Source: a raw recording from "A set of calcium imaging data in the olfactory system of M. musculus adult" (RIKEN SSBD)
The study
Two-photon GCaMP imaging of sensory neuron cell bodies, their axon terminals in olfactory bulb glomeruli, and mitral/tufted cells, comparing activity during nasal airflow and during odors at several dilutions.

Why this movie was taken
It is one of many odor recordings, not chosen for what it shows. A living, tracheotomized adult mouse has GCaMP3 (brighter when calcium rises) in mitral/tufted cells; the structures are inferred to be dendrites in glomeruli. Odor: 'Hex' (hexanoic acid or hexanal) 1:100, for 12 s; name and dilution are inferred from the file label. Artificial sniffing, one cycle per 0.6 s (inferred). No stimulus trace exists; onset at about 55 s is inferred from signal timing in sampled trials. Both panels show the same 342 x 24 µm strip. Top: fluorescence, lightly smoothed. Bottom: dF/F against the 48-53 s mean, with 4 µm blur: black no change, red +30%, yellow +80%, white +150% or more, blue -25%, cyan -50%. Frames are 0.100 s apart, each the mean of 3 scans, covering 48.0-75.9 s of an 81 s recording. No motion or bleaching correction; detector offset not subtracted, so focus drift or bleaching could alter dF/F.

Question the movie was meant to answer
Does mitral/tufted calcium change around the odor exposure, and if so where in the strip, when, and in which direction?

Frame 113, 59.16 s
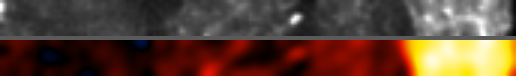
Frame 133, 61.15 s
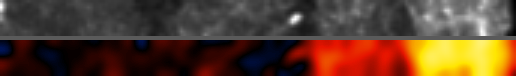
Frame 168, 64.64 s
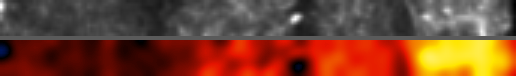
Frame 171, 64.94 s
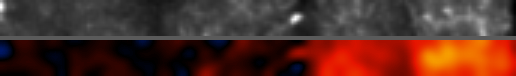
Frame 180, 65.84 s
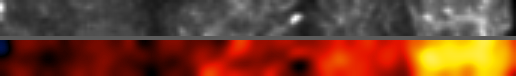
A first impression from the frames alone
A single strand in the weakly responding central patch stays up only while the odor is on. Seen: a small positive focus is present at 55.97 s while the patch around it is at or below baseline. It recurs at the same place at 56.77, 58.36, 59.16, 60.75, 61.55, 63.15, 66.33 and 67.13 s, including sniff troughs when the rest of the patch is dark. In several frames (59.16, 61.55, 63.94, 66.33 s) it extends obliquely across the patch, and the fluorescence panel shows a faint line there that is hard to see before odor. It is weak at 67.33 s and no longer stands out by 69.32-70.32 s. Notes 6 and 18 tentatively put such streaks down to tissue movement. However, the focus appears before the 56.7-58 s shift of the compact spot, and it fades near odor offset while the movement-type edge beside that spot persists to the end. Inference: it could be one dendrite or axon of an odor-activated cell passing through or under a glomerulus of another identity, with tonic rather than sniff-locked calcium. A focus shift that brings a bright process into the plane remains a serious alternative.

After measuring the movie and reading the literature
Odor-driven fiber crosses a differently timed olfactory patch
In four of four recordings of one spot in one mouse's smell center, a thin fiber crossing a weakly responding patch lights up during the odor and pulses with each artificial sniff at a different moment from the tissue around it, probably because it belongs to a cell serving another glomerulus.

The first reader saw a faint oblique streak that rises only while odor is on, and worried that it was movement. The streak is real and odor-linked in 4 of 4 movies. They are repeats of one field and one odor, so this is one strand, with no other odor or blank to compare.

After correcting drift, a line about 5 um wide crosses the central patch. In movie 18, strand minus flank is flat before odor, reaches half-maximum in the onset frame of the strongly responding right glomerulus, climbs to about 0.29, and falls to half about 0.2 s after that glomerulus does. No other line in the patch comes near it (at most 0.017 against 0.034-0.051).

Tissue does drift by 0.9-1.9 pixels during odor, and the image changes from pre-odor to odor. But the strand appears while vertical displacement is at most 0.3 pixel. At offset the drift stays, the rest of the image hardly changes (0.96-0.98), and the strand loses 62-107% of its excess. Depth itself was not measured. Averaging three scans and smoothing can widen the line but cannot create it; it is visible in the unregistered fluorescence.

One part of the reading is wrong: the strand is not tonic. It pulses at the 1.67 Hz sniff rate, strongly only during odor. It stands out in the patch's troughs because its phase differs, by 62-77 degrees, or 26-40 without any flank subtraction. Its fast signal resembles the right glomerulus: seeding from there gives 0.44-0.62 on the strand and about 0 elsewhere in the patch.

What went against a neat story: the phase difference from the right glomerulus depends on how much flank is subtracted and varies along the strand, so I withdraw any lag between them. Unlike that glomerulus, which declines to about 0.6, the strand does not decline. A residue of 16-38% remains after offset in three movies.

Best reading (about 70%, inferred): a mitral/tufted process of an odor-driven glomerulus, in or outside the strip, lying within or just under a patch of other identity. Main rival (about 20%): a sister cell native to the patch.

Nearest opened paper is PMC3610170, which attributes diffuse activity beyond active glomeruli to lateral dendrites. What is left is one resolved process with a different sniff phase from its surroundings, a modest addition. The likely source paper was not available. Practical point: a glomerulus-sized average can mix elements with different sniff phases.

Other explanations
1. A branch native to the patch's own glomerulus (a sister cell with different phase and gain): about 20%. For: sister-cell diversity is established (stated in PMC6597857; abstract of PMC5890244), and the strand's phase is not cleanly that of the right glomerulus. Against: fast onset and offset like the right glomerulus, while the patch is slow and outlasts the odor.

2. Movement or focus shift: about 4%. For: the image does change between pre-odor and odor (structure correlation 0.87-0.93, against 0.98-0.99 within pre-odor); drift of 0.9-1.9 px develops; excess correlates with displacement at 0.56 and 0.40 in 16 and 18. Against: only 0.05 and 0.10 in 19 and 20; onset without drift; drift persists after offset; sniff modulation grows only during odor. Depth is not measured, and drift could inflate the slow rise in 16 and 18.

3. An axon, or a lateral dendrite below the patch: not separable in one plane; a variant of the best explanation.

4. Scatter from the hot glomerulus: under 1%; scatter cannot make a thin line at 110 um or more.

5. Registration, averaging or display artefact: under 2%. The strand is visible in unregistered fluorescence in all four movies.

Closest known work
Nearest: PMC3610170 (opened at passages). Same: two-photon, sniff-locked mitral/tufted dendrite signals in the glomerular layer, and activity outside the active glomerulus attributed to its cells' lateral dendrites. Differs: inferred from diffuse wide-field signal, no single process. Left as new: one resolved process with its own sniff phase inside a patch of different phase.

PMC6597857 (opened at passages): artificial inhalation; diverse inhalation timing across mitral and tufted cells, and cites sister-cell diversity. Differs: somata and neuropil.

PMC6096045 (opened at passages): superficial tufted cells with a lateral dendrite parallel to the glomerular layer, candidate anatomy. Differs: slice morphology, dendrite in the external plexiform layer.

PMC3578271 (opened at passages): odor-responsive juxtaglomerular cells cluster near like-tuned glomeruli; some cell types extend across glomeruli. Differs: bulk dye, somata.

PMC6325062 (opened at passages): young mitral cells contact neighboring glomeruli, then keep one. Anatomy only.

PMC4219419 (opened at passages): functional maps; one tuft in one glomerulus.

PMC5890244 (abstract only): sister-cell response diversity. PMC10448113 (abstract only): larval Xenopus multi-glomerular cells.

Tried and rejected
- Movement as the cause: equal-displacement windows around offset, displacement at onset, image similarity across offset; all against it.
- Tonic signal: rejected.
- A measured time lag between strand and right glomerulus (I first put it at 35-55 ms): withdrawn, because it depends on flank weight and on position along the strand.
- Exact copy of the right glomerulus: rejected on adaptation, not on phase.
- Lines elsewhere, pre- and post-odor masks: negative.
- Strand-seeded correlation map is circular on the strand itself; replaced by the right-glomerulus-seeded test.
- Cycle-average plots: too coarse, not used.

